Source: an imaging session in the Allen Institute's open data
# A few degrees of gaze alter which cortical cells answer a picture

A mouse trained to report changes of picture was given eight pictures it had never seen. It worked for 26 minutes and then quit. While it worked, its eye stayed close to one position. Once it had quit and stopped running, the eye began to roam, and the same pictures landed on different parts of the retina.

That accident exposed how narrowly excitatory cells in the upper layers of primary visual cortex are tuned. A shift of three or four degrees could halve a cell's response and wake another cell. In the idle mouse, an eye movement roused the population as much as a real change of picture did. And most cells that seemed to be suppressed by running had lost the eye position they needed.

## The circuit and the session

Layer 2/3 pyramidal cells receive visual input largely through layer 4 and pass their results to higher visual areas. Each answers to particular features within a small patch of the visual field, its receptive field. Local inhibition keeps most of them quiet most of the time, and inputs related to movement and arousal adjust their sensitivity.

This Allen Institute session followed 164 such cells, 175 micrometres deep, in a 99-day-old male mouse carrying the calcium indicator GCaMP6f. The mouse was head-fixed on a running disc. For an hour a picture flashed for 250 milliseconds every 750 milliseconds, and licking when the picture changed earned water. A few flashes were omitted. Five minutes of grey screen came before and after, and ten repeats of a film ended the session.

Response sizes below are percentage rises in a cell's fluorescence, with the glow of surrounding fibres removed. A cell is "active" on a flash if it produced a detectable calcium event. That glow can inflate the count of active cells, so a stricter count without it is given for the main comparisons. Eye angles are estimated from the size of the eye and are approximate.

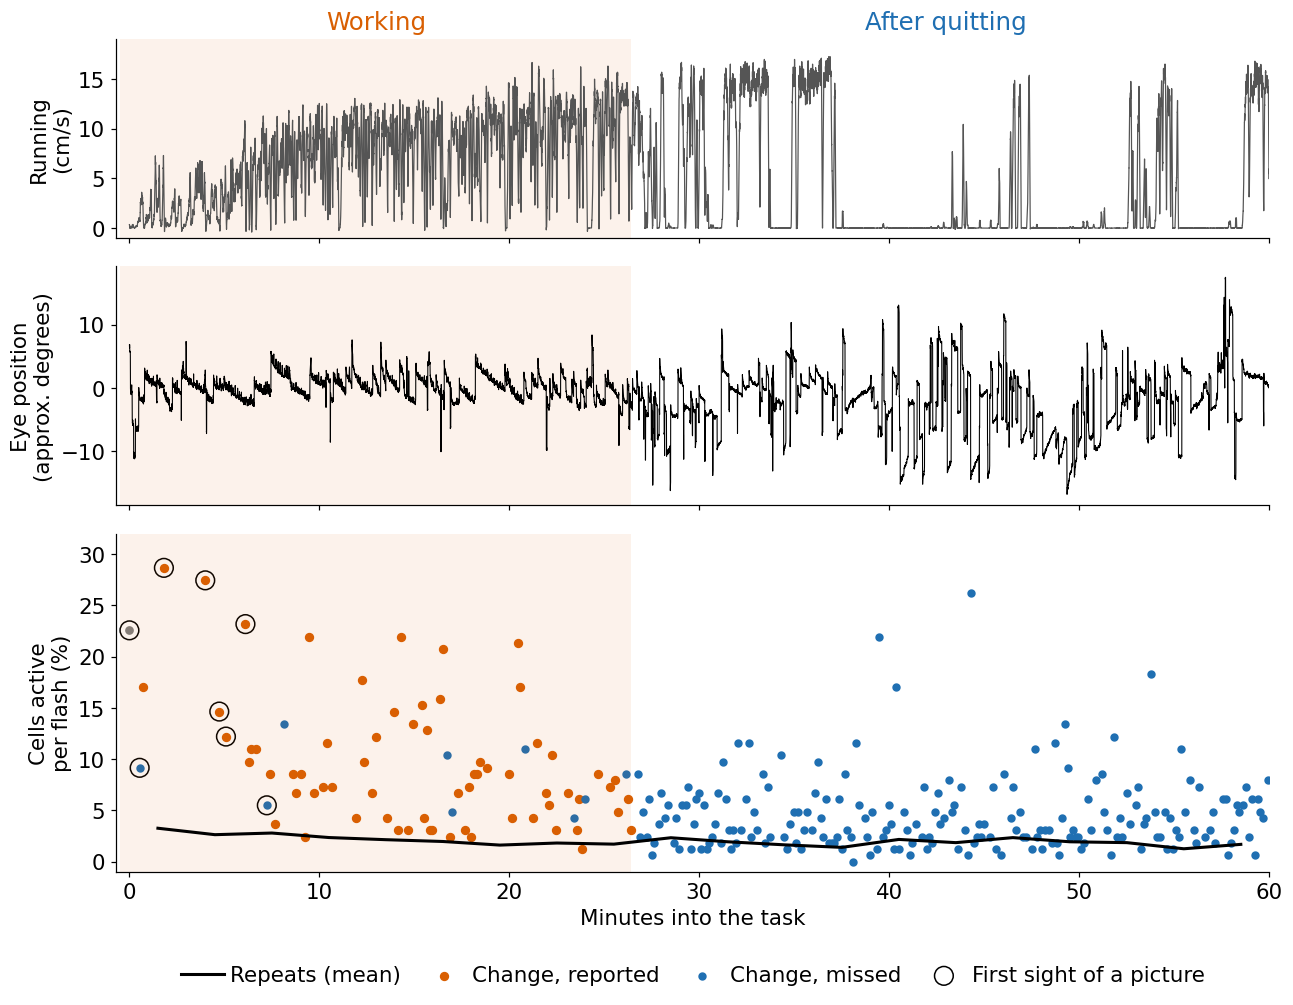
The mouse reported 67 of the first 76 changes, typically after 460 milliseconds. It was also impatient, licking on 4 of 13 sham changes and cutting short 214 of 303 trials with an early lick. It reported none of the remaining 199 changes. Horizontal eye position spanned about 6 degrees during work and during later running, but about 20 degrees when the idle mouse sat still. Saccades, the eye's quick jumps, rose from about 3 to 7 per minute after quitting.

The basic code was sparse. Ninety-five cells (58%), the "picture cells", responded reliably, by more than 2%, to at least one picture, and 83 of them did so to only one or two. An average flash activated about four cells. Five cells supplied 31% of all flash-evoked activity.

## Where the eye points

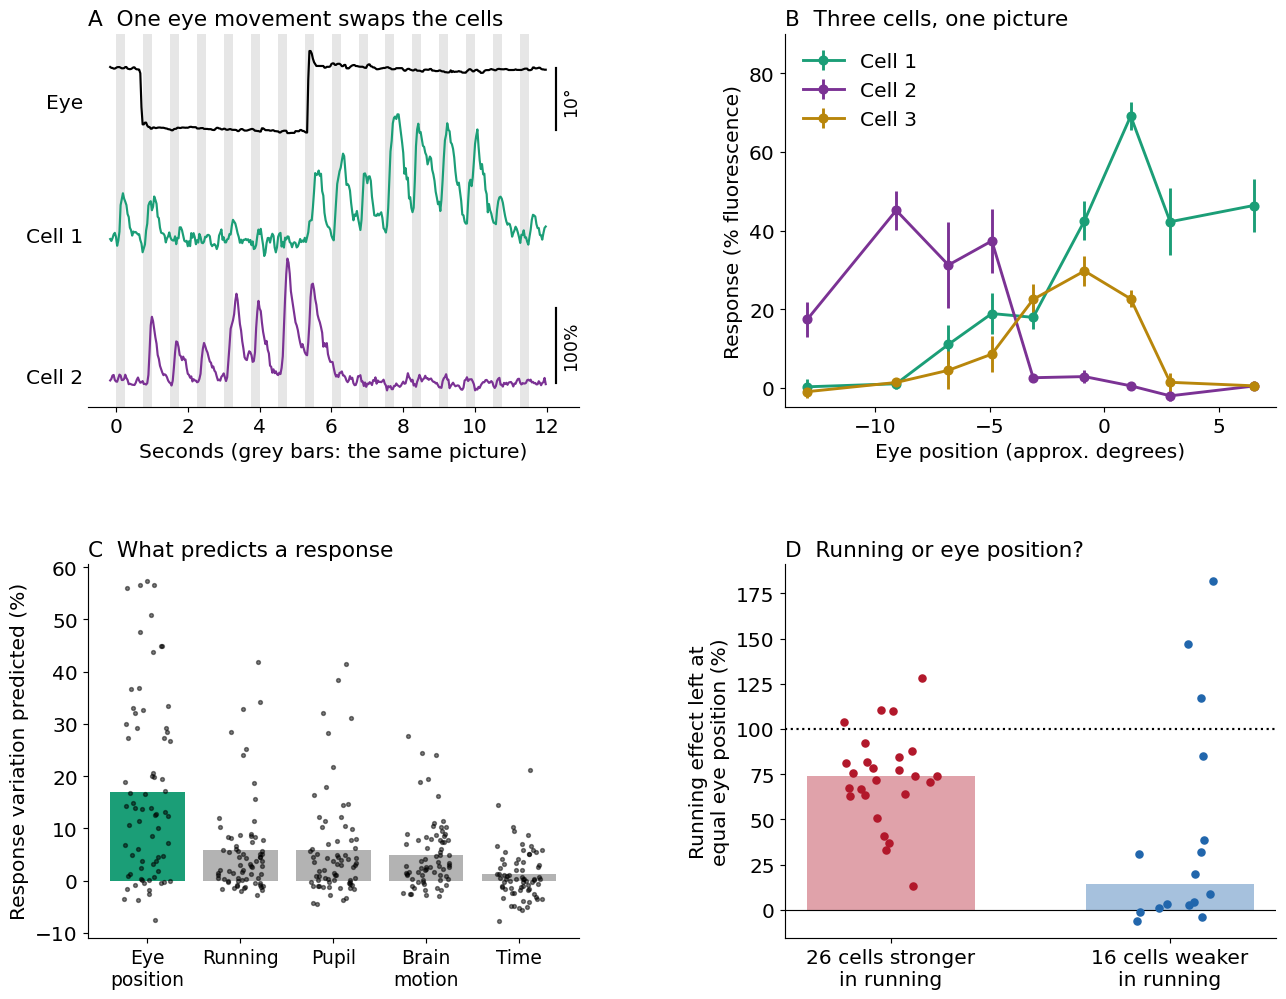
**1. Eye position selects the responding cells.** Panel A shows an especially clear case. The same picture keeps flashing, the eye jumps away and back, and two cells trade places. Each cell has its own best eye position for that picture (panel B). Eye position significantly shaped the responses of 67 of the 95 picture cells. Among the 40 most position-dependent responses, a shift of about 3.5 degrees from the best position typically halved the response.

After the mouse quit, horizontal eye position predicted on average 17% of the flash-to-flash variation in the 71 strongest cell-and-picture pairings, tested on held-out trials, and 57% in the best case (panel C). Running and pupil size each predicted 6%, brain motion 5% and elapsed time 1%. With the mouse sitting still, eye position still predicted 13%, and pupil size almost nothing. During work, with the eye steady, it predicted only 4%.

The population mostly changed its membership. Of 27 responses larger than 10% with the eye centred, 12 stayed that large when it moved more than 5 degrees (typically 8) to one side, and 21 others rose to that size. A readout that had learned the eight pictures at central gaze identified 77% of single flashes there in the resting mouse, but 46% beyond 8 degrees (chance is 12.5%). One that had learned all positions recovered 70%. Picture identity was therefore still present, in partly different cells.

The probable mechanism is the receptive field itself: moving the eye slides an edge or texture into or out of it. If eye position instead turned a cell's gain up, or pulled it into focus, the cell should favour the same position for every picture. It did not. In 23 cells with position-dependent responses to several pictures, the position profile repeated well for the same picture (correlation 0.79) and hardly at all between pictures (0.15).

**2. Running strengthens some cells, but most apparent suppression comes from the eye.** After quitting, the mouse alternated between running and sitting. Twenty-six picture cells responded more during running, typically threefold, and 16 responded less. About five cells in total would pass this test by chance.

The running mouse, however, held its eye near the centre. At equal horizontal eye positions, the enhanced cells kept a median 74% of their running effect. The suppressed cells kept only 14% (panel D). Twelve of the 16 lost more than half of the effect, and just three stayed significantly suppressed. Most were cells that needed an off-centre eye, which running rarely provided, so how running would affect them at their best position is unknown. The net benefit of running was modest. Picture cells as a group responded 15% more, or 19% more with the eye centred, and the mean over all cells did not clearly change.

A wide pupil, the usual sign of arousal, reproduced little of the enhancement by itself. With the eye centred and no recent saccade, the enhanced cells responded by 10% in a still mouse with a narrow pupil, 12% in a still mouse with a wide pupil, and 26% in a running mouse. Neuromodulators released during running, acting on pyramidal cells and their inhibitory neighbours, are a likely cause. Other work shows that running recruits several classes of interneuron during vision (Pakan and colleagues, eLife, 2016), but none was recorded here.

## What the circuit treats as new

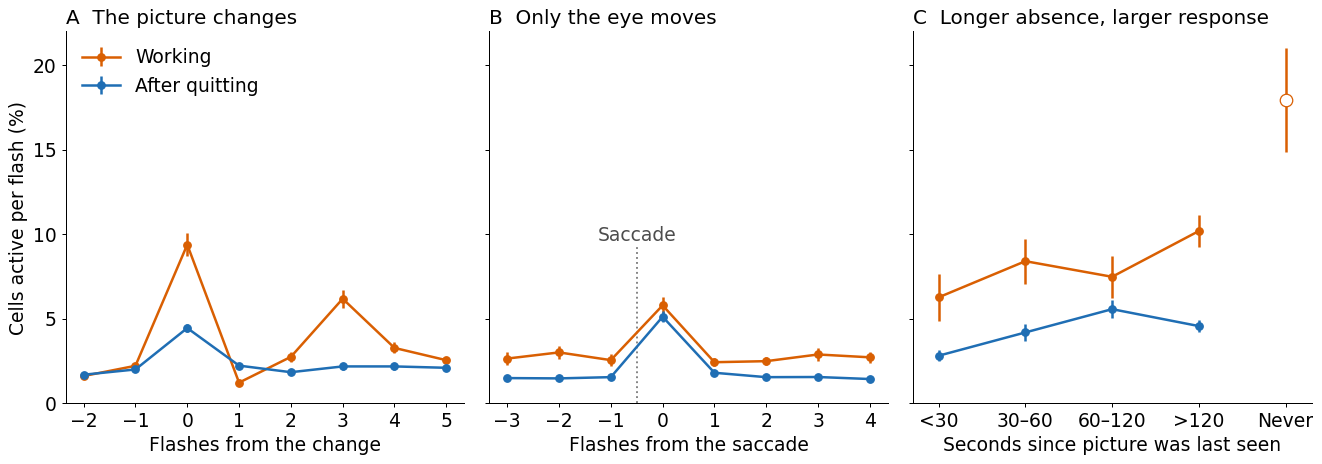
**3. A saccade can rouse the population as much as a change of picture.** In the idle mouse, a repeated picture with no saccade nearby activated 1.4% of cells. A real change activated 4.5% (panel A). The first flash after a saccade, with the picture unchanged, activated 5.1% (panel B, 179 flashes). The stricter count agreed, at 1.2%, 2.4% and 2.7%. The surge was brief. The last flash before the eye moved was ordinary (1.5%), and the second flash afterwards nearly so (1.8%). Over the whole task, saccades under 4.5 degrees multiplied the number of active cells by 2.2, and those over 8 degrees by 3.7.

The simplest explanation is adaptation. Repetition tires the inputs in use, and either a new picture or a new eye position brings in rested ones. A network with depressing synapses is known to reproduce both cortical activity and mouse errors in this task (Hu and colleagues, PLoS Computational Biology, 2021).

Two observations suggest that this is incomplete. Cells newly brought onto their favoured position did not overshoot clearly more than cells that were well placed both before and after. And the 21 saccades made in front of the plain grey screen also raised the share of active cells, from 0.9% to 2.4%. Arousal probably contributes, since the pupil widened after four saccades in five, although large dilations without a saccade raised activity only 1.6-fold. In other experiments, saccades in head-fixed mice come with attempts to turn the head (Zahler and colleagues, eLife, 2021), and the pulvinar nucleus of the thalamus sends visual cortex a non-visual saccade signal (Miura and Scanziani, Nature, 2022).

During work, a saccade activated under 6% of cells and a change about 9%, and the mouse was not obviously fooled. It licked after 9 of 39 post-saccade flashes (23%), against 15% of ordinary repeats and 88% of real changes. The small excess over repeats could be chance.

**4. The cells carry a trace of each picture for about a minute.** The response to a change collapsed by the very next flash, but it recovered slowly. In the idle mouse, a picture returning within 30 seconds activated 2.8% of cells. After 30 to 60 seconds it activated 4.2%, and after one to two minutes 5.6%, with no further gain beyond that (panel C). Mean fluorescence responses doubled over the same range. In the working mouse, the count rose from 6.3% at the shortest absences to 10.2% beyond two minutes.

The dependence on absence held after allowing for the picture, its predecessor, running, gaze and time in the session, though during work it was not significant by the stricter count. It survived the other pictures shown in between, so it belongs to the particular picture and is not general fatigue. Longer absences also held more of those pictures, so either they or time itself could be erasing the trace. A slowly recovering depression of the synapses that each picture uses, here or earlier in the visual pathway, would produce it.

This session also caught the first time the mouse ever saw each picture. Those eight flashes activated 18% of cells, against 9.6% when each picture next came round, and seven of the eight pictures showed the drop. This result is less secure. The stricter count fell only from 5.3% to 4.4%, and all first sights came within the opening eight minutes, when responses were generally high. Novel pictures are known to drive these cells more than familiar ones (Garrett and colleagues, eLife, 2020). This session hints that some of that advantage goes within one encounter.

**5. The change response shrinks around the time of quitting, but the picture stays legible.** Leaving first sights aside, changes activated 8.6% of cells during work and 4.5% afterwards (3.7% and 2.4% by the stricter count). Repeats fell less, from 2.3% to 1.8%. The gap was present within about 250 milliseconds, before any rewarded lick. Running did not restore it: changes seen by the idle but running mouse activated 4.4%. Yet the population still identified the new picture on 95% of the ignored changes.

A task-related input that amplifies fresh visual drive is a plausible cause, but the evidence is mixed. The mouse quit only once, so motivation is entangled with growing familiarity. The drop fits best about five minutes before the last reward. The difference in mean fluorescence, 2.4% against 1.8%, was not significant once time, running and picture absence were allowed for. And the seven changes missed during work activated as many cells as those reported (8.4% against 8.6%), although seven is too few to settle whether these cells sway the decision to lick.

Reward brought its own pattern, visible in the orange curve of panel A. After a reported change, the next flash activated only 1.1% of cells, against about 2% before the change, though the stricter count showed no such dip. The third repeat, which arrived just as licking ended, rebounded to 6.3%, and this rise showed in both counts. Changes after quitting produced neither dip nor rebound. The mouse braked, its pupil narrowed and its eye shifted as it drank, so the pattern probably reflects stopping and restarting, and need not be a reward signal.

## Early cells, blank-screen cells and quiet cells

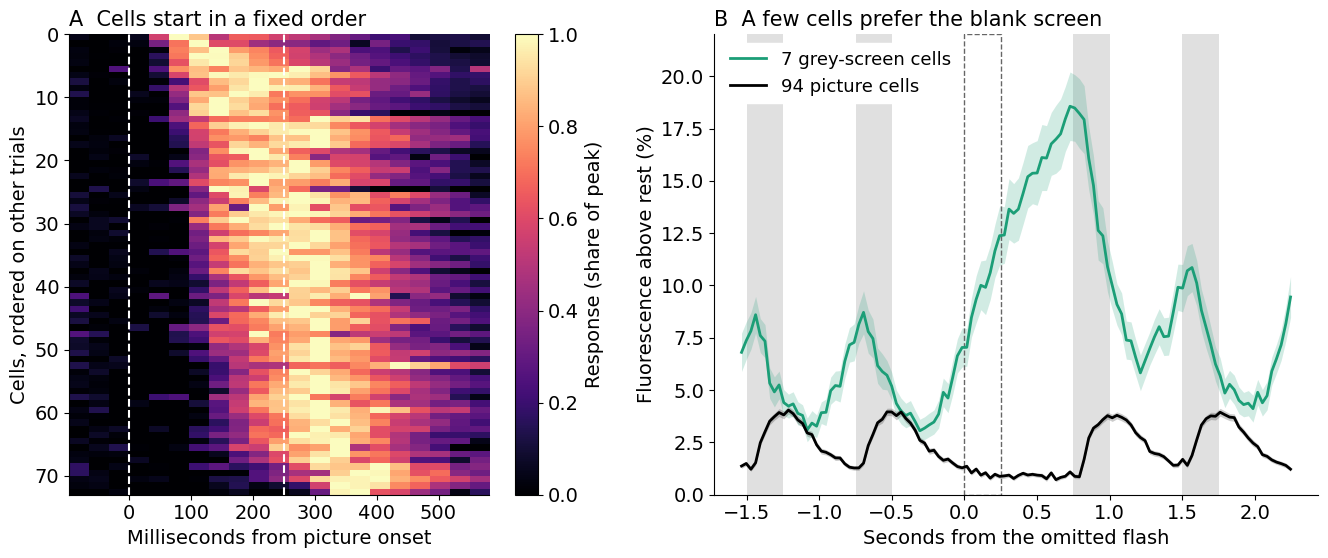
**6. Each cell has its own delay.** Among the 73 cells with responses large enough to time, fluorescence reached half its peak a median 136 milliseconds after picture onset. The middle 80% spanned 84 to 201 milliseconds. Five cells reached that point only after the picture had gone, and may be answering its disappearance.

The order was very stable (panel A). Separate halves of the trials gave nearly the same ranking (correlation 0.94), with a median discrepancy of 7 milliseconds. A cell early for one picture tended to be early for another (0.68, in 26 cells). Neighbours were no more alike in timing than distant cells, so there was no sign of a travelling wave. Changes did not speed the cells up: their larger responses were about 10 milliseconds later than those to repeats.

Delay thus seems largely a property of the cell. One guess is that early cells are driven directly from layer 4 and late ones rely more on local recurrent excitation. Differences in firing duration and calcium handling could also contribute.

**7. Seven cells prefer the blank screen.** These cells, 4% of the population, were the only ones significantly more active when a flash was omitted. As a group they ran opposite to the picture cells, climbing through each grey gap and falling when the next picture came (panel B, where shaded bars mark the pictures). Their activity late in the gap was more than six times that during a flash. An omission let the climb continue, to nearly five times their usual activity.

This looks like a signal of violated expectation, but the long grey periods show that most of these cells need no expectation to fire. In the final five minutes of grey, which the mouse spent mostly running, the group was almost as active as during omissions. It supplied 69% of all detected activity then, while 71 other cells produced no event at all. In the grey period before the task it reached only 40% of its omission level, yet still supplied 63% of all activity, against 16% during the task. Two of the seven gained little or nothing from prolonged grey, and one of those was also a picture cell.

The probable mechanism is release from inhibition: pictures would recruit interneurons that hold these cells down, and a blank screen would let them go. In this patch of cortex, detectable "spontaneous" activity was mostly the work of a few cells that pictures suppress, and just two cells supplied about half of it.

**8. Few cells respond to nothing.** Sixty-nine cells fell short of being picture cells, but 28 of them had small, consistent picture responses. Of the other 41, 23 followed the film reliably across its repeats. That left 18, two of which were blank-screen cells. Only 16 cells, 10% of the population, had no clear relation to anything shown (5% to 15%, depending on how strictly film responses are judged).

Those 16 were alive and about as cleanly recorded as the rest. They produced a median 0.8 events per minute, against 2.1 for picture cells, and their largest transients were typically 140%. Responding to the pictures did not predict responding to the film, which drove 48% of picture cells and 61% of the others.

The likeliest reading is that the quiet cells never met their feature at the right place on the retina. The true number of silent cells is unknown, because cells that never light up are hard to find. Imaging of this kind also misses most isolated spikes (Huang and colleagues, eLife, 2021).

## What this adds up to

In this one mouse, layer 2/3 described what fell on the retina, weighted by how recently it had fallen there. Running, and perhaps engagement, scaled that description, while eye position changed which cells carried it. The tissue drifted by about a cell's width over the session, which weakens comparisons of early with late. Drift cannot explain cells trading places within a second and then trading back.

One speculation follows. A circuit that detects change through adaptation will also be roused by its owner's eye movements. A steady eye, which this mouse kept for as long as it worked, would leave the picture as the main thing that changes. Whether that steadiness is a strategy or a by-product of running, this session cannot say.

